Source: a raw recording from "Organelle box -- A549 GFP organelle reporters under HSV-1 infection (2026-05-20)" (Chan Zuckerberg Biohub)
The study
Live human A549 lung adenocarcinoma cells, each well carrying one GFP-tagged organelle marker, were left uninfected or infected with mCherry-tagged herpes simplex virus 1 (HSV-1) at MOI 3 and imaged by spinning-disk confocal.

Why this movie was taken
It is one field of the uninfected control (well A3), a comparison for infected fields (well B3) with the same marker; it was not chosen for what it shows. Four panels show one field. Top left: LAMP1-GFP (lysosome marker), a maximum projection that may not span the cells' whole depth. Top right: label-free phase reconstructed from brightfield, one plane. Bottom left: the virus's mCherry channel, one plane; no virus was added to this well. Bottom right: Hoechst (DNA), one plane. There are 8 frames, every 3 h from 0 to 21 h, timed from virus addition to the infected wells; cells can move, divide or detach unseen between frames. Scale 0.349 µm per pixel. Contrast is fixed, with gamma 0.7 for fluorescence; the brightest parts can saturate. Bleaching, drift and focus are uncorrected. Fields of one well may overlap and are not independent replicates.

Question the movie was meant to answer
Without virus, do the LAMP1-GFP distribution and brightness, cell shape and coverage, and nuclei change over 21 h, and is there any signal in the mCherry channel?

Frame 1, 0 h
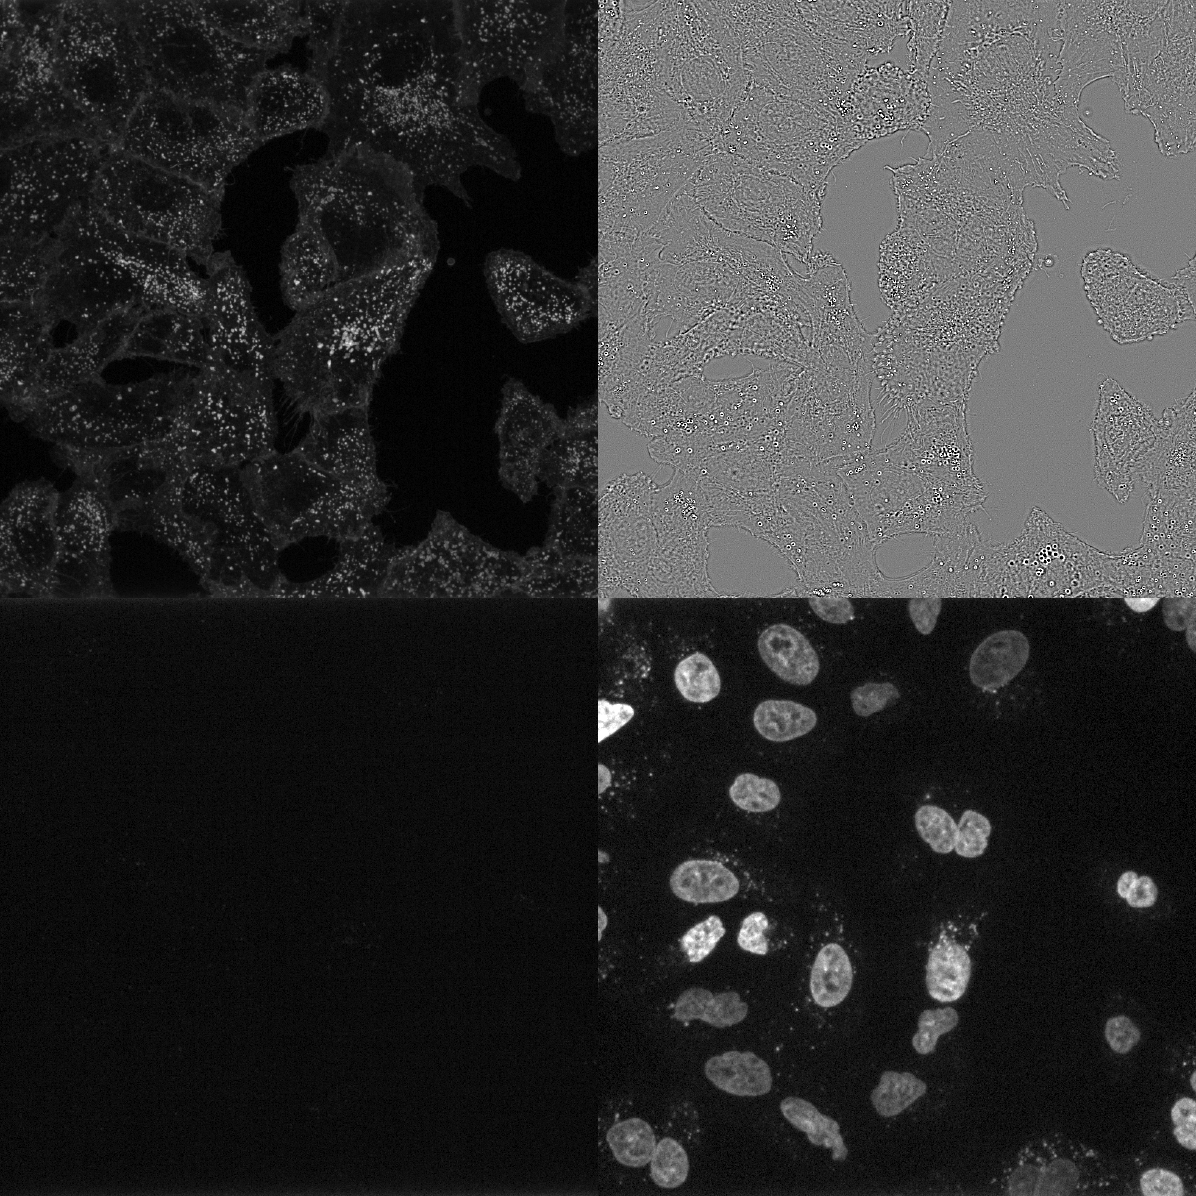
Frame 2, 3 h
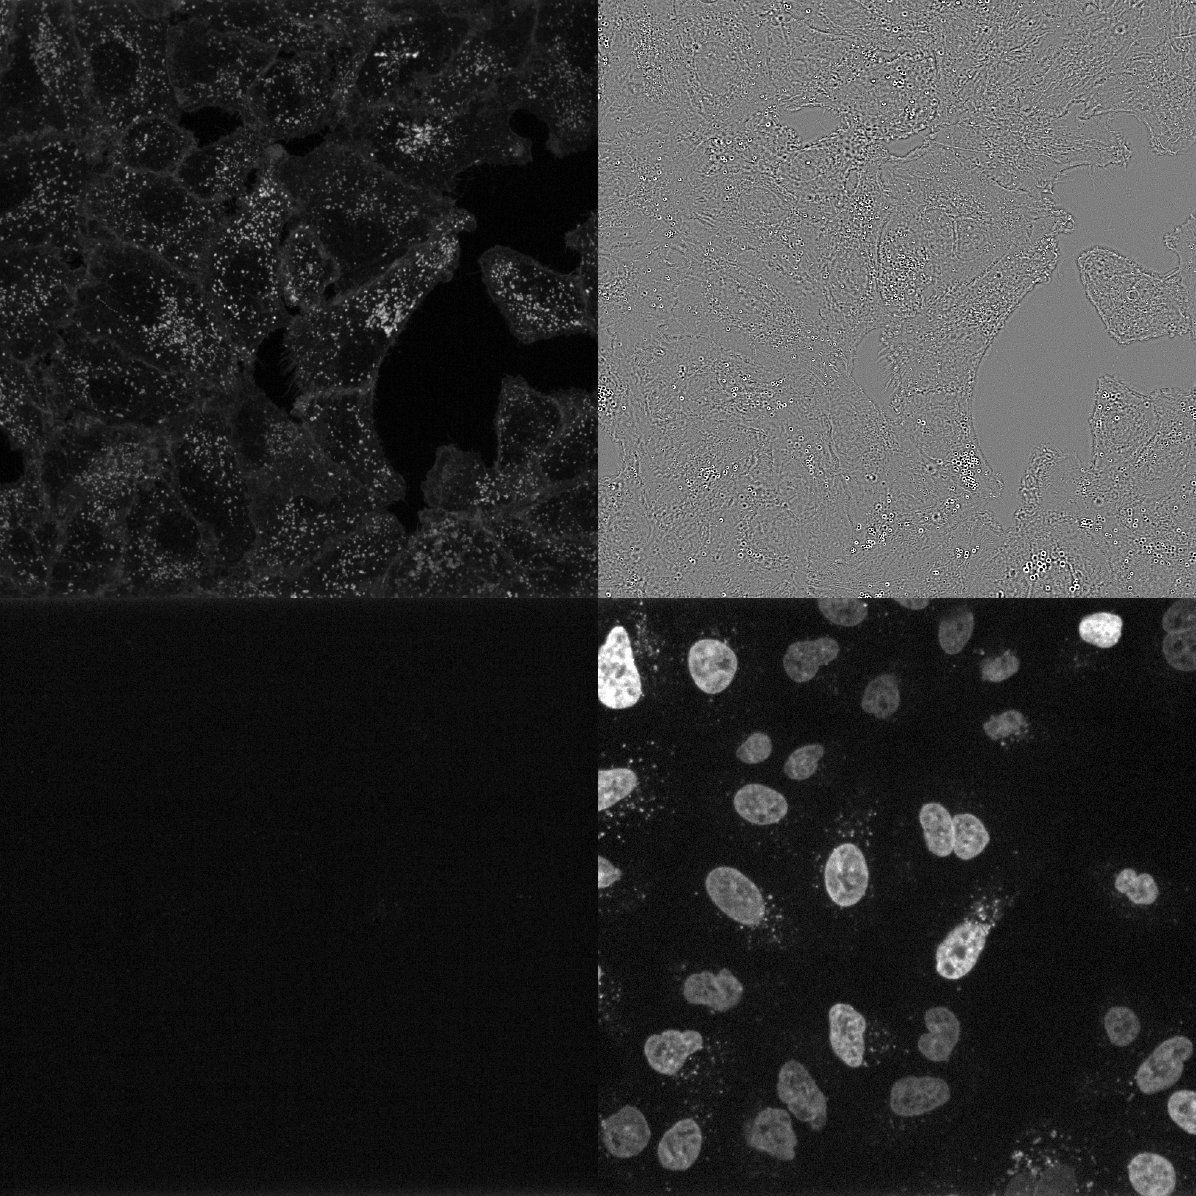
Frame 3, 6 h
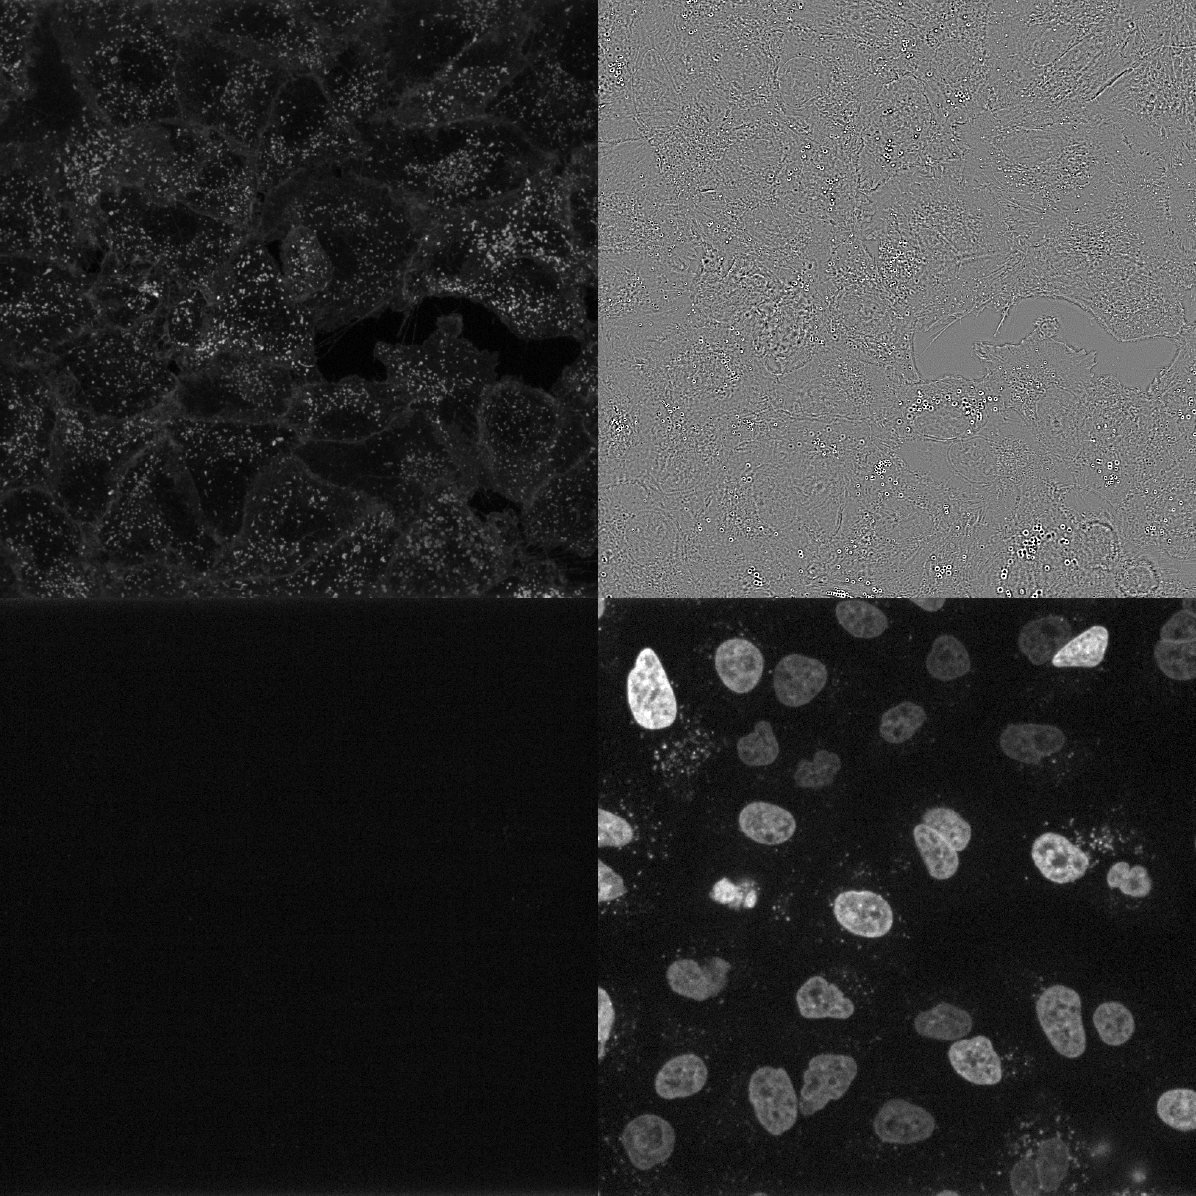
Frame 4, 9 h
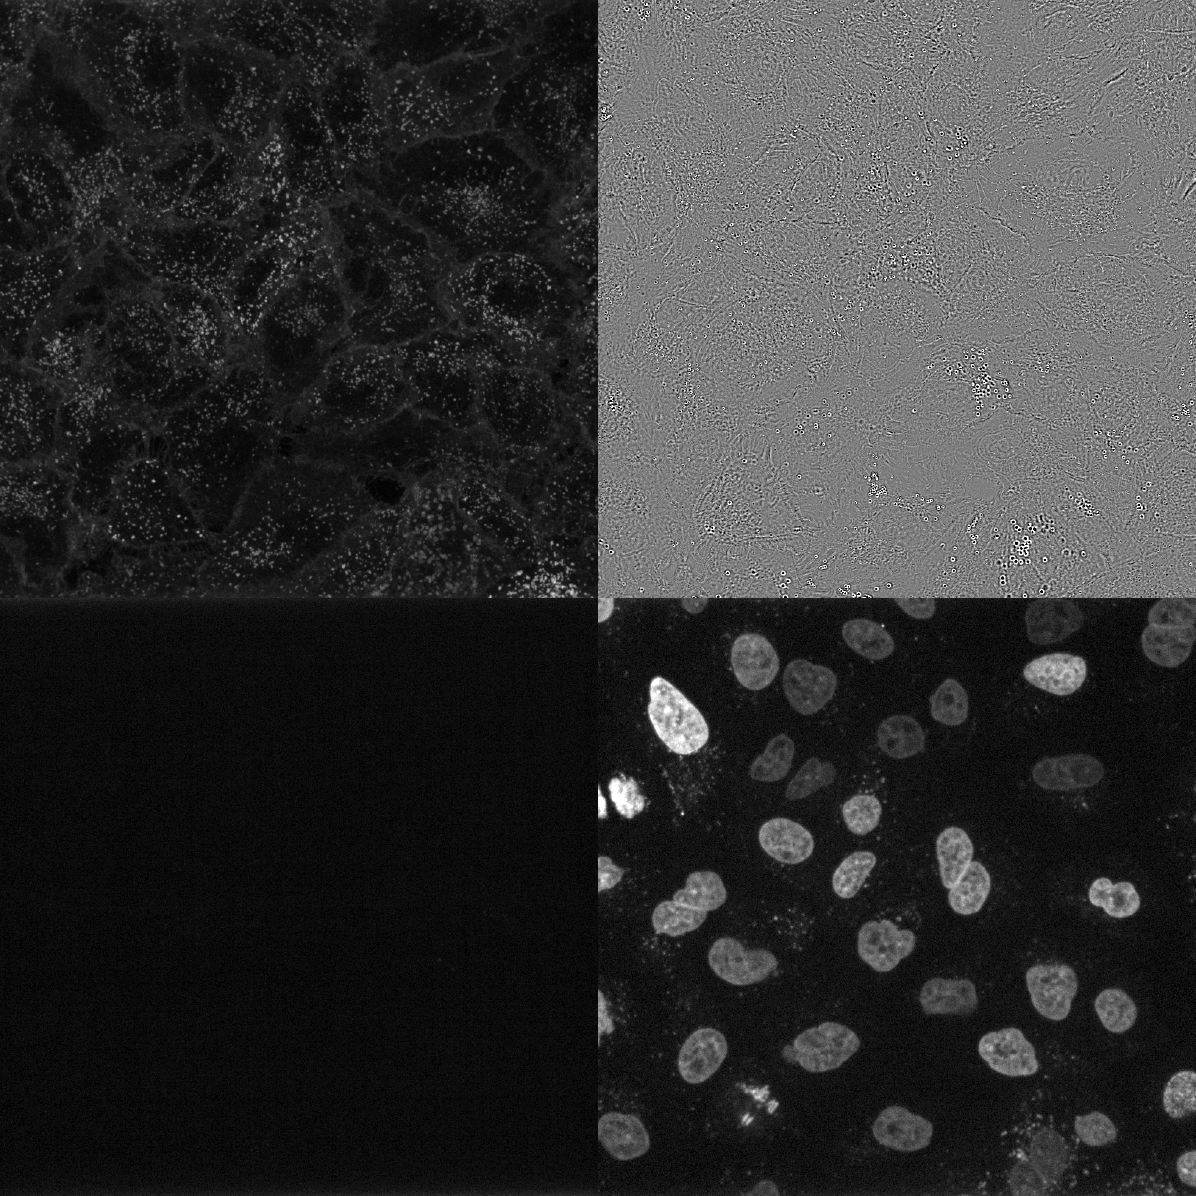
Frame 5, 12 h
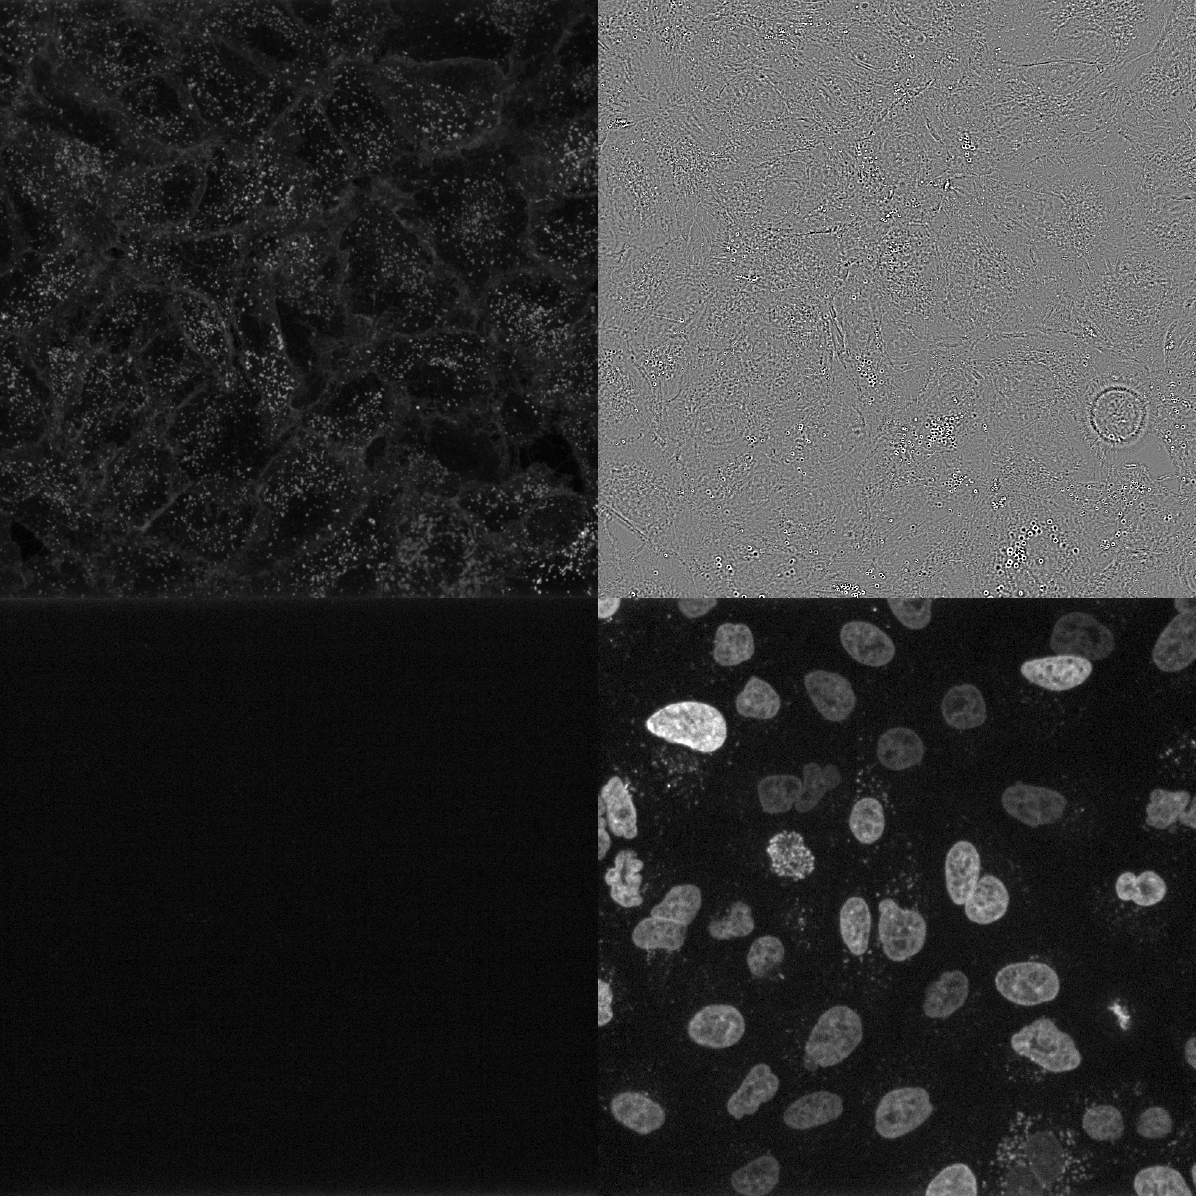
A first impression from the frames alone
A persistent nuclear pair gives way to four unequal DNA bodies, possibly a multipolar division of a binucleate cell. Seen: two nuclei stay pressed together and turn as a unit from 0 to 15 h. At 18 h they are replaced by two irregular nuclei and two much smaller bodies, one compact and bright, with refractile granules nearby. At 21 h three interphase nuclei and a lobed neighbour remain close together, and a granule clump without compact chromatin lies a short way off. Established: binucleate cells can carry extra centrosomes and divide into unequal sets. Inference: one cell made several daughters of different DNA content, perhaps losing one fragment. Death of one nucleus, or neighbours moving in, could look similar.

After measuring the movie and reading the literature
Two-nucleus cell gives four unequal DNA bodies
In one uninfected lung-cancer cell, two touching nuclei that had stayed together for 15 hours were replaced by 18 hours by two large and two small DNA bodies, which fits an abnormal division, although the division itself and the number of its poles were not seen.

The division itself was not filmed, and the DNA test cannot say whether the small bodies came from the pair. With that first, here is what one event shows.

Cells with two nuclei usually arise when a division fails to finish. They can carry extra centrosomes, and their next division often goes in more than two directions (established).

In this uninfected field two touching nuclei stay together in 6 of 6 frames from 0 to 15 h. At 0-3 h one LAMP1-GFP outline encloses both. The GFP at their contact never rises above its flanks by more than 0.8 grey levels, while four of five neighbouring pairs judged to be in separate cells show 3.6-29.6. This supports one binucleate cell; the fifth control shows that a border can be missed.

At 18 h the pair is replaced by a lumpy nucleus, a curved one, a small smooth one and a small compact one, about 54, 27, 10 and 9% of the signal, stable across thresholds and unsaturated. Their sum is 1.22 of the pair. Ordinary divisions in these movies gave 0.88-1.49, so this fits, but so do the two large bodies alone at 0.99.

Several measurements go against the fuller story. The granule clump at 21 h was already in the neighbouring cell from 9 h. The three nearest candidates at 21 h hold only 0.59 of the 18 h signal. The lobed neighbour halves as another nucleus appears, so it may have divided itself. The two large bodies lack a border at 18 h, but their likely successors have one at 21 h. The lineage after 18 h is therefore open. A single Hoechst plane could also have brought a small body into view.

Of three persistent pairs followed, this outcome occurred in one; the others did not divide. Bright small bodies side by side appeared in 1 of 32 uninfected frames, this one. None of the four other movies showed a second case.

Best reading: an abnormal division of one binucleate cell (about 65%), multipolar at about 45% overall. Missegregation in a two-way division, unrelated nuclei and death of one nucleus remain rivals. Cause, centrosomes and ploidy are untested.

The record has no paper. The nearest paper opened filmed binucleate bronchial cells making unequal tripolar divisions; unequal DNA in multipolar daughters, spontaneous multipolar mitosis and multipolar mitosis with failed cytokinesis in lines including A549 are also in print. What remains is one incomplete example, useful mainly as a reminder that uninfected fields contain abnormal nuclei (inference).

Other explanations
1) Bipolar division with missegregation, A/B being lagging chromatin or micronuclei, about 20% (inside the 65%). For: C+D = 0.99 of the pair; no ridge between B and C or A and B. Against: A is large and smooth. C (54%) and D (27%) are also not the equal halves a normal bipolar division would give. 2) A and B are unrelated: neighbours or nuclei entering the Hoechst plane, about 20%. For: single plane, crowding, 3 h gaps, imperfect matching. Against: nearby nuclei have successors by eye; paired bright small bodies are rare (1 of 32 frames). 3) Death or fragmentation of one nucleus, about 12%. For: B compact and refractile; 21 h total 0.59. Against: A, C, D keep interphase texture; the 21 h clump pre-exists. 4) Two mononucleate neighbours dividing, about 3%. Against: one outline at 0-3 h and no ridge in 6 of 6 frames; the ridge test can miss borders (1 of 5 controls). 5) Saturation, gamma or splice: rejected (<1%; maximum grey 129-228).

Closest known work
Nearest: PMC5355243 (opened): live imaging plus FISH in HBEC and MeT5A cells; a binucleated cell underwent tripolar mitosis giving three daughters with different chromosome counts; 50% and 54% of aneuploid cells came from multipolar divisions of binucleated cells. Same: binucleate parent, unequal products. Differs: cell type, asbestos, division filmed. PMC12128980 (opened): lung cancer lines including A549; multipolar mitosis, failed cytokinesis, fusion of progeny; differs in CDK2 inhibitor. PMC2289843 (opened): highly variable DNA in multipolar daughters, measured in 3D. PMC6721694 (opened): heated MGC-803 and MCF-7; polyploids from cytokinesis failure or fusion divide multipolarly more often than bipolarly. PMC13325660 (opened): spontaneous multipolar mitosis, about 1-2%, in MCF10A. PMC3208627 (not opened; opening only): multipolar mitosis in tetraploid cells. Left as new: only one unfilmed example in an untreated A549 LAMP1-GFP well; no new principle.

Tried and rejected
First GFP border profile withdrawn: its minimum was at the line's end in most frames; redone with the contact located in the middle of the line and with controls. DNA total as proof of origin: failed, since ordinary divisions read 0.88-1.49. Watershed split the 12 h and 15 h pair wrongly, so only pair sums are used. Automatic matching is unreliable here, particularly 18->21 h. Granule clump as a dead daughter: rejected as evidence. Could the projection or display have produced it? Unequal sizes could partly come from the single Hoechst plane cutting nuclei at different heights; the GFP maximum projection could hide or add borders; gamma and 8 bits were undone only approximately. None of these readily explains the replacement of two nuclei by four bodies, but the plane could have brought A or B into view. Tests that cannot be run: spindle and centrosomes, full-depth DNA, 5 min imaging.

